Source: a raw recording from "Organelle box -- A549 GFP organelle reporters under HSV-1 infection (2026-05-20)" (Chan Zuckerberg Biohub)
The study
Live human A549 lung adenocarcinoma cells, each well carrying one GFP-tagged organelle marker, were left uninfected or infected with mCherry-tagged herpes simplex virus 1 at MOI 3, and imaged by spinning-disk confocal every 3 h. The collection pairs organelle, label-free, nuclear and virus signals.

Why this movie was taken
It is one field of the uninfected control (well D5, 9 fields), for comparison with infected cells carrying the same marker (well C5, 16 fields). No virus was added here. Four panels of one field: top left, GFP-tagged RAB11A, a recycling-endosome marker (maximum projection, which may not span the cells' full depth); top right, label-free phase, one plane; bottom left, the virus's mCherry channel, one plane; bottom right, Hoechst (DNA), one plane. Eight frames, at 0, 3, 6, 9, 12, 15, 18 and 21 h after virus was added to the infected wells; 0.349 µm per pixel. Contrast is fixed, gamma 0.7; the brightest parts can saturate. Bleaching, drift and focus are uncorrected. Cells can move, divide or detach unseen between frames. Fields of one well may overlap and are not independent replicates. The field was not chosen for what it shows.

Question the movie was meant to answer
Without virus, what do the RAB11A signal, the cells and their nuclei do over 21 h, and does anything change in the mCherry channel?

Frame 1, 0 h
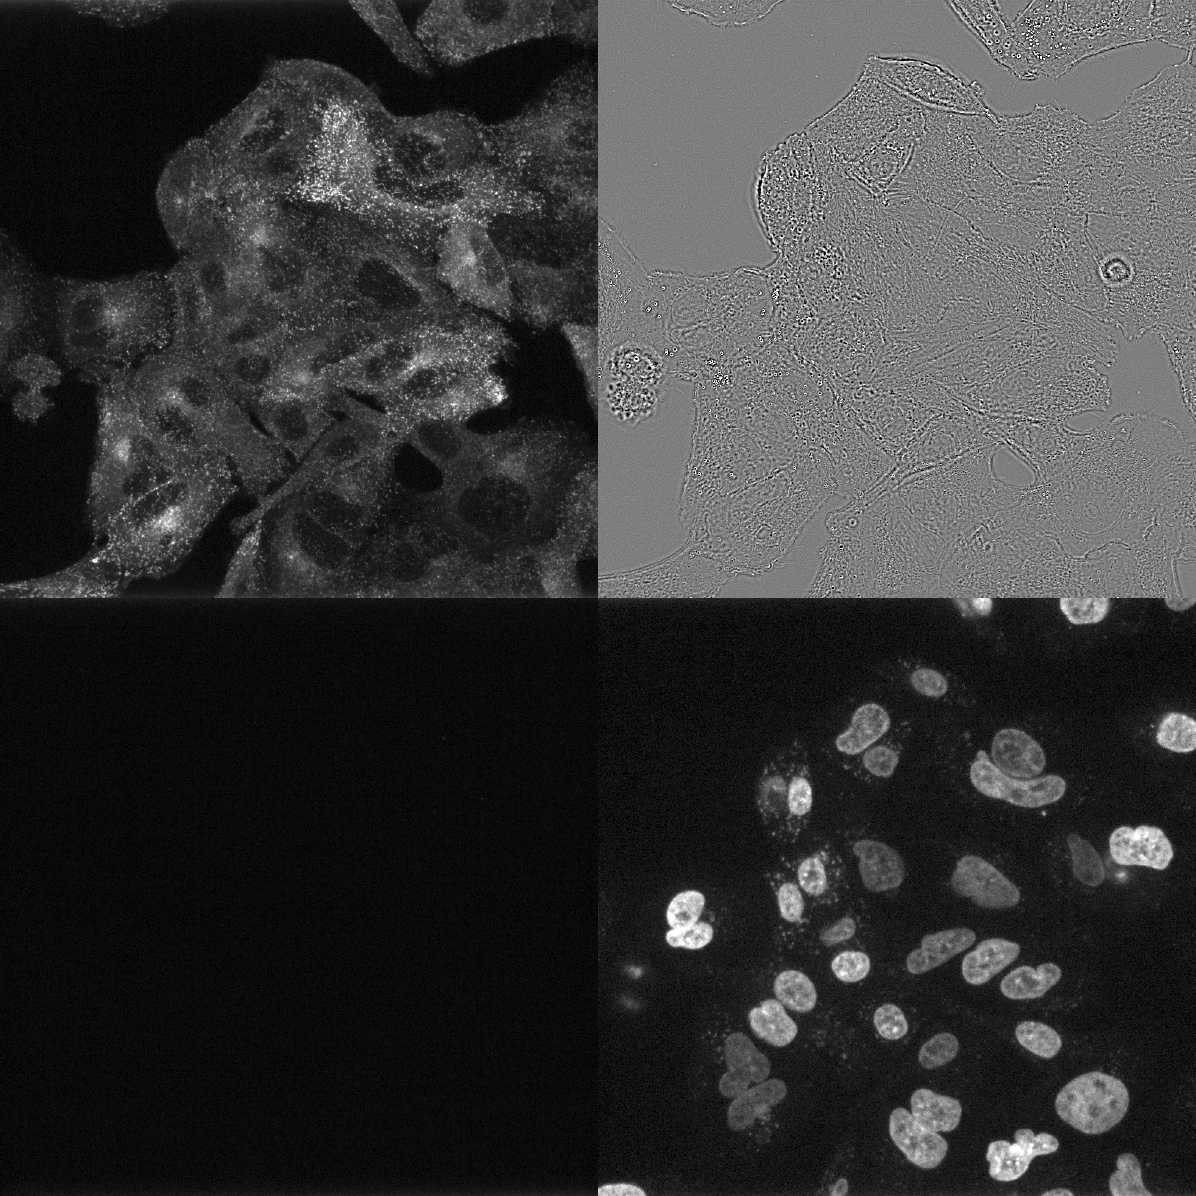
These are A549 lung adenocarcinoma cells growing as a spread, adherent island, with RAB11A marking their recycling endosomes. RAB11A is a small GTPase that switches between a membrane-bound, GTP-loaded form and a soluble form held in the cytosol. On membranes it recruits motors and tethers that return internalised receptors to the cell surface, often by way of a cluster near the centrosome. In other work, herpes simplex virus takes its envelope from recycling endocytic membrane and needs RAB11 for it (PMC8262985). This uninfected field shows what the compartment, cells and nuclei do without virus.

At the start the recycling system looks intact. Many cells have a juxtanuclear RAB11A concentration and puncta scattered toward their edges, over a diffuse, probably cytosolic pool; nuclei are comparatively dark. Levels differ widely between neighbours, probably from uneven expression.

The cells are flat and in contact, with open space for spreading. Their interphase nuclei vary in size and DNA signal, and several are lobed or paired, as expected of an aneuploid cancer line. One cell at the island's margin is probably finishing division: it has rounded into two touching, granular lobes, each with RAB11A puncta and its own blurred DNA spot, lying out of the Hoechst plane. Hoechst specks around some nuclei may be dye in lysosomes. The mCherry channel is empty, as expected without virus.

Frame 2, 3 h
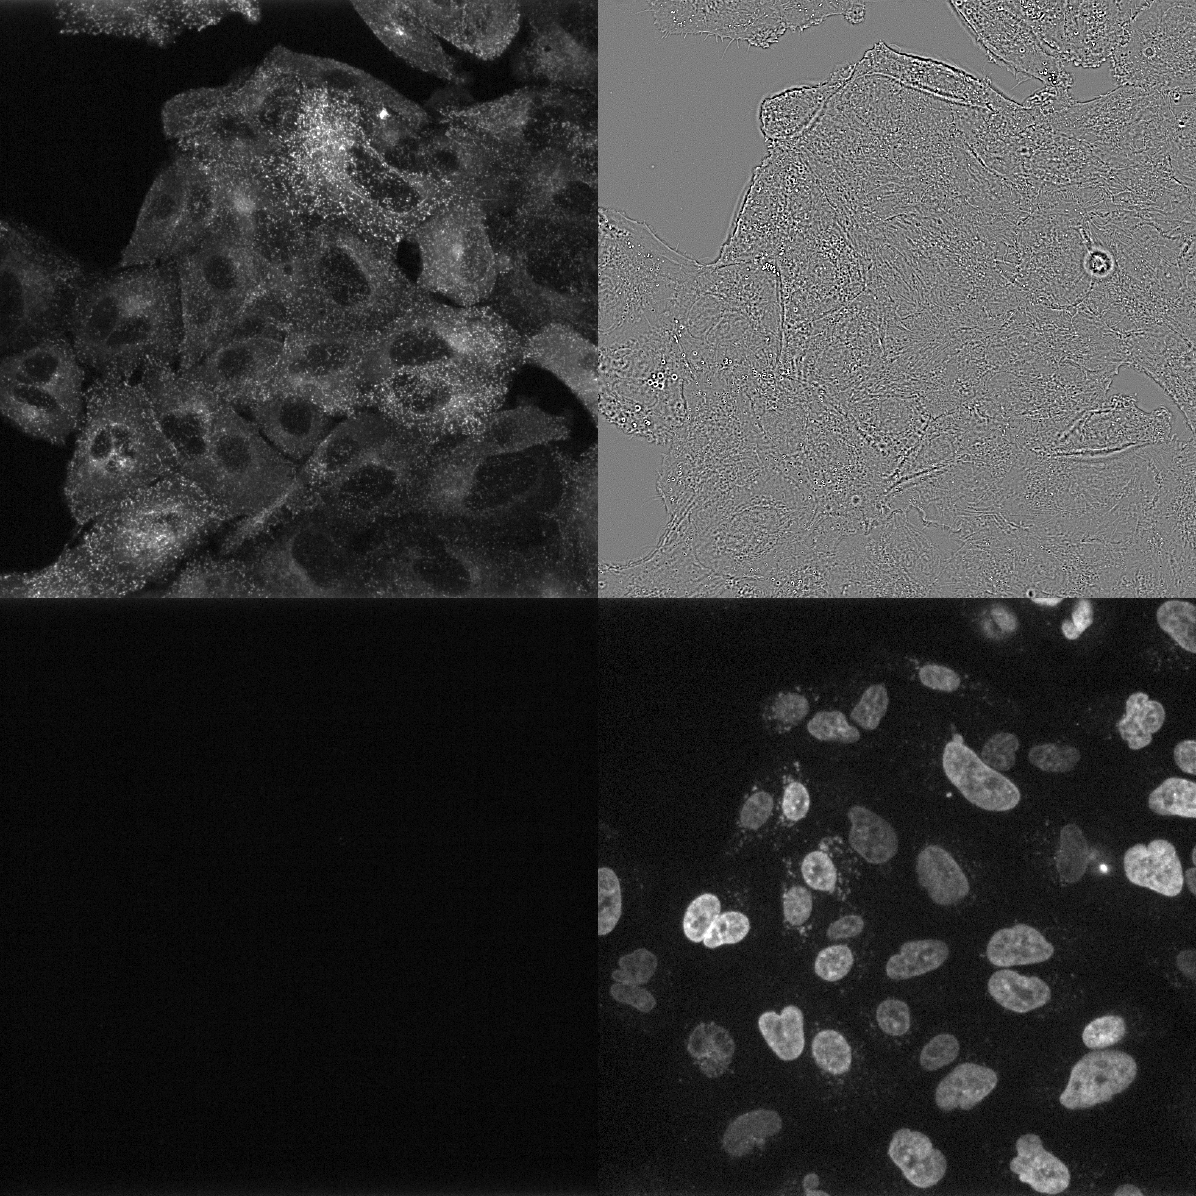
The island is closing its gaps while the recycling system stays intact. Cells have spread into the bay on the open side and sealed a small hole in the sheet, probably by actin-driven protrusion, as RAB11 traffic returns adhesion receptors to moving edges in other cells. Field area free of cell signal has fallen from about 25% to 15%, although a small new gap has opened between the upper bright cell and a neighbour. Nuclei shift and reshape with their cells: one crescent nucleus has become a broader bean.

RAB11A remains punctate, but its arrangement changes cell by cell. In one bright pair, a cluster at the free edge has dispersed into puncta around both nuclei. Elsewhere, one cluster lies in the hollow of a lobed nucleus. A compact bright spot in the dimmer cell bordering the upper bright cell could be pericentrosomal gathering or an aggregate.

The two-lobed marginal cell has probably completed division and respread: flat, granular cytoplasm with two open nuclei now occupies its place. Whether a membrane separates the two is unclear. A small rounded body elsewhere now has a compact Hoechst spot, probably a dead-cell remnant or a focus change. The mCherry channel is still empty.

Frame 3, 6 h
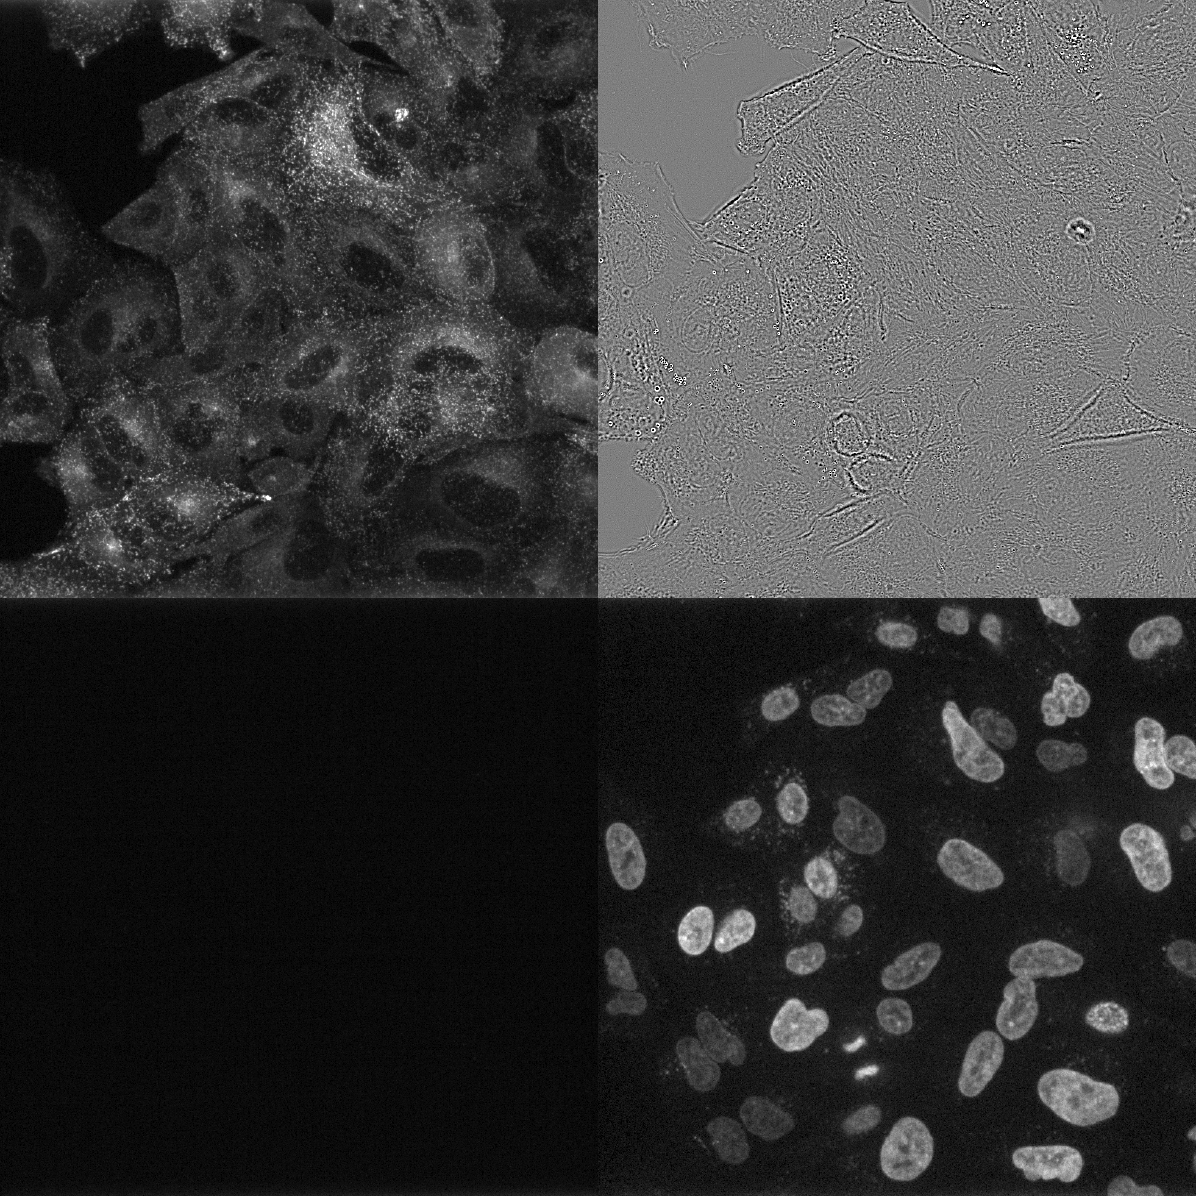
The cells are proliferating as well as spreading, and one dividing cell shows where its recycling endosomes go. In it, late anaphase or telophase has separated two compact, parallel chromosome plates by about 10 µm, and two rounded halves in phase suggest cytokinesis is under way. A RAB11A focus sits on the outer, polar side of each plate, stronger at one pole, as expected if endosomes gather at the spindle-pole centrosomes. In HeLa cells the RAB11 effector FIP3 moves onto membranes over the centrosomes in anaphase, then to the furrow and midbody (PMC3310825). No furrow enrichment is distinct here.

Two more divisions probably finished unseen. At the lower margin, the bright RAB11A cell with one nucleus is replaced by two nuclei, each with a RAB11A cluster on its outer side, as if daughters kept or regrouped endosomes around separated centrosomes. The neighbouring lobed nucleus is similarly replaced by a pair, though its lobes could simply have parted. A small nucleus with speckled, condensed chromatin may be entering prophase.

Spreading cells have closed the gap on the far side and narrowed the upper cleft. The compact RAB11A spot persists, larger. The rounded body remains but its Hoechst spot is gone, favouring a focus change. mCherry stays empty.

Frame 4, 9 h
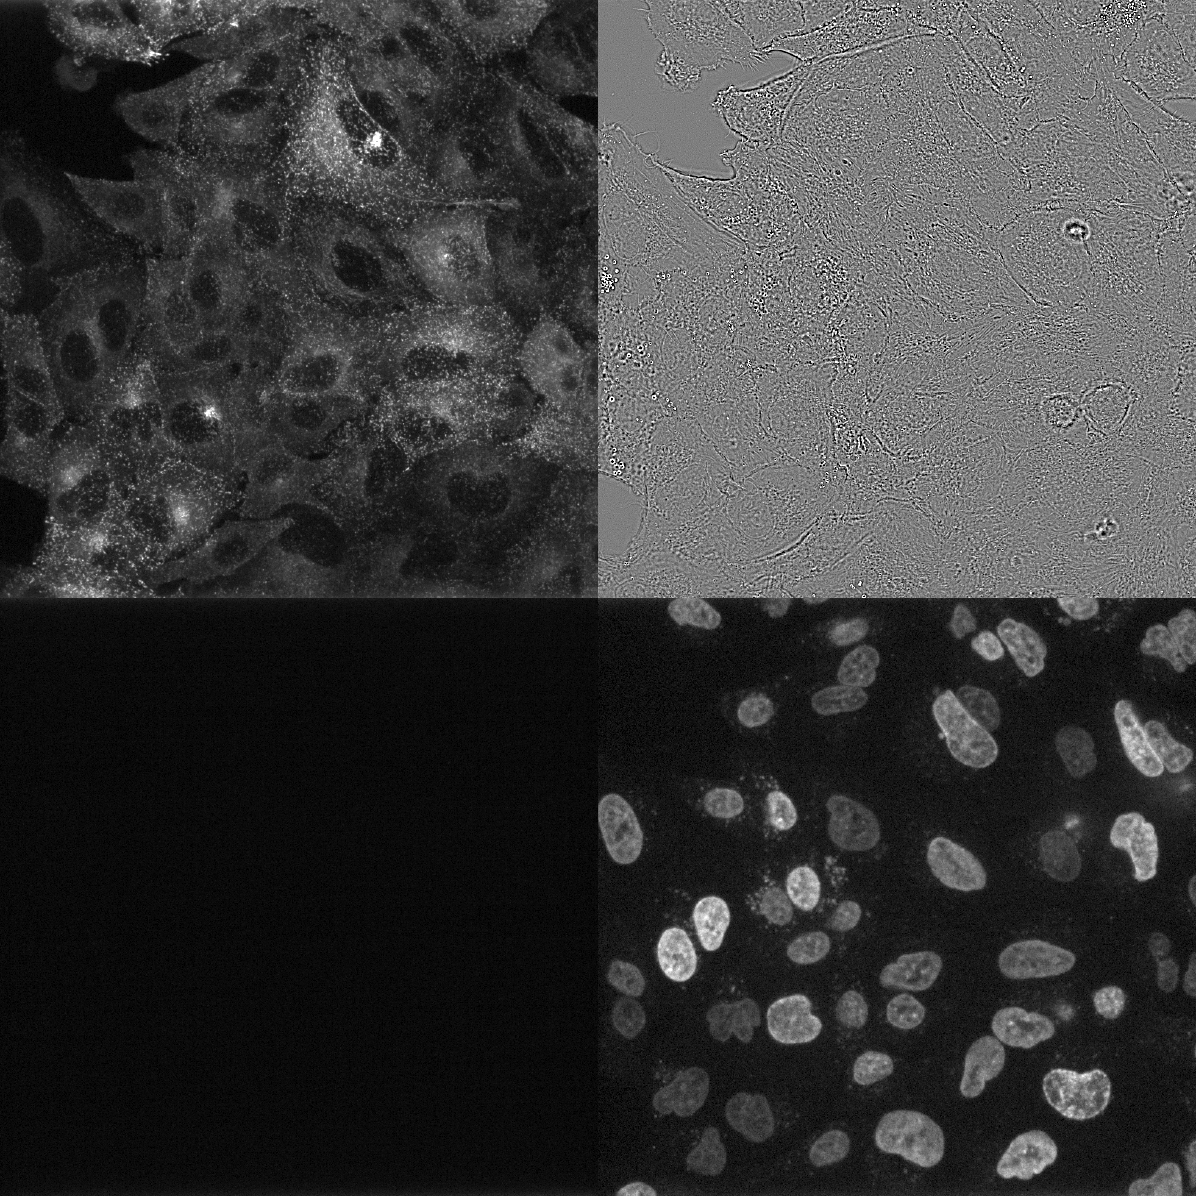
The sheet keeps proliferating: one division has finished, another is ending and a third may be starting. The anaphase plates have become two separated, decondensed interphase nuclei, and the cells around them are flat again, so chromatin reopening and respreading took less than 3 h. The speckled nucleus I suspected of prophase has probably divided, since two rounded bodies now touch there; one holds a small, compact nucleus, the other only blurred Hoechst, probably out of focus. A large, notched nucleus nearby now shows coarse, bright chromatin along its rim, possibly early prophase.

RAB11A is gathering beside some nuclei. A bright cluster has appeared in one nucleus's notch, as expected if dynein draws recycling endosomes to a centrosome there. The upper compact spot is larger still, about 15 µm² against 5 and 9 µm² before, but it now overlies the bright cell's nucleus, whereas earlier it lay in the dimmer neighbour. One centrosome cannot explain both places, so a loose aggregate over the cells, or two separate clusters, fits better.

Cells keep advancing into the bay. Blurred Hoechst has returned at the persistent rounded body, supporting a focus effect. mCherry stays empty.

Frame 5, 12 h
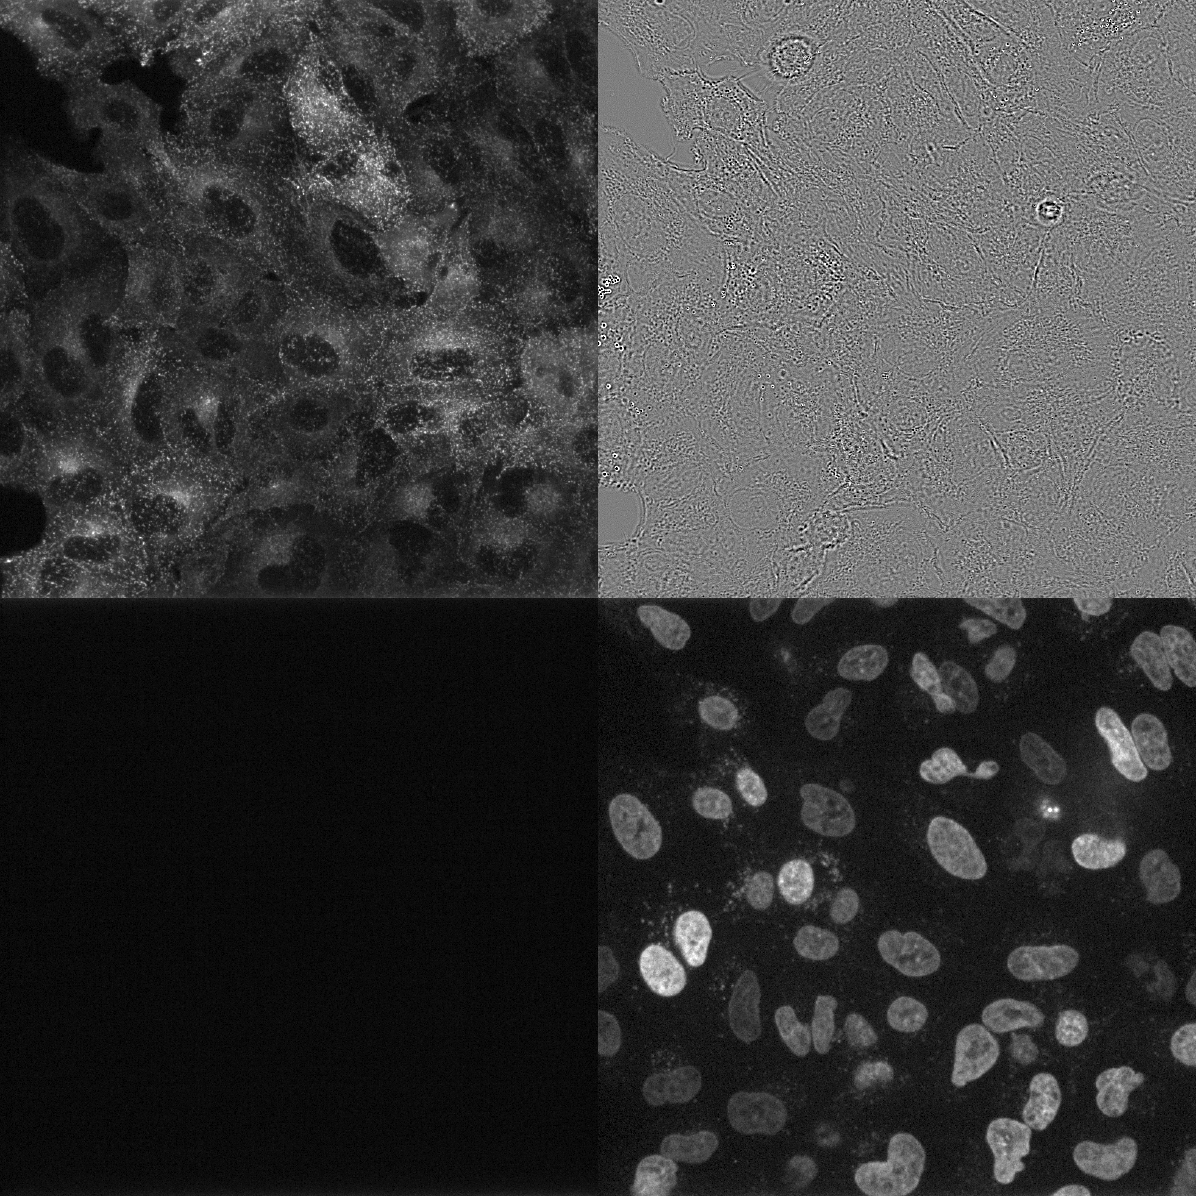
Several cells have completed division, and one daughter may have inherited its DNA unevenly. In the bright RAB11A cell, two irregular nuclei probably replace the large nucleus. One has a thin DNA-stained neck to a small lobe, perhaps from a lagging or bridged chromosome, though squeezing or nuclear lobulation could also produce it. The suspected prophase nucleus has probably become two lobed nuclei, and the notched nucleus with the RAB11A cluster a close, parallel pair. At the lower margin another cell has probably just divided: two touching rounded bodies, each with a dim, defocused nucleus, replace one nucleus.

RAB11A changed with these cells. Puncta fill the elongated bright cell, and the upper compact spot is gone. Since that spot had not stayed with one nucleus, its loss cannot be tied to mitosis; an aggregate that moved or broke up remains possible. In the parallel pair, signal now lies between the nuclei.

The earlier touching rounded bodies have flattened, supporting respreading daughters. The persistent body now holds compact, very bright Hoechst fragments, favouring a dead-cell remnant with focus variation. A newly rounded cell near the bay may be entering mitosis, but its DNA is blurred. The bay narrows; mCherry stays empty.

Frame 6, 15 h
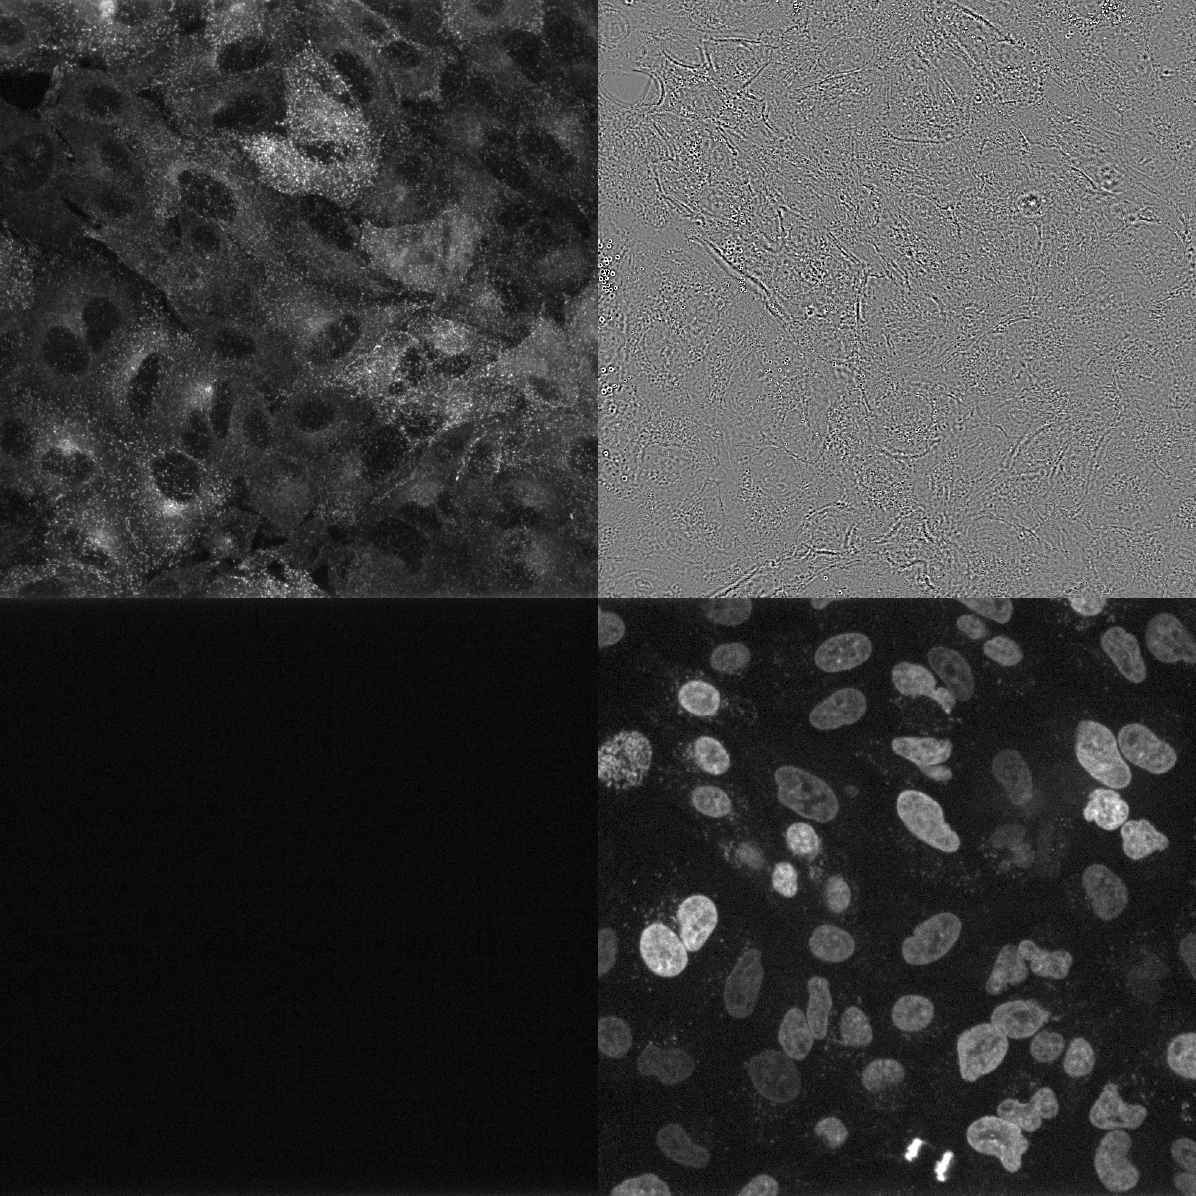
The cells keep dividing as the sheet becomes nearly confluent, so filling the open space has not yet stopped the cycle. At the lower margin, two compact, bright chromosome plates mark anaphase, probably from the large notched nucleus there at 12 h. At the opposite margin, a large nucleus has become rounded and coarsely granular, as expected when condensin compacts chromatin in prophase.

At least three divisions probably finished unseen: a bright round nucleus, a bean-shaped one and an elongated one are each replaced by a pair. Clumped, lobed chromatin in one pair suggests nuclei still reopening. The DNA-stained neck is no longer distinct, but a small lobe remains beside its nucleus, so missegregation stays unproven. The rounded cell near the bay has flattened; whether it divided is unclear.

RAB11A clusters have sharpened beside several nuclei, including the parallel pair, consistent with interphase pericentrosomal gathering. The bay is almost sealed, though a narrow cleft separates some neighbours. mCherry stays empty.

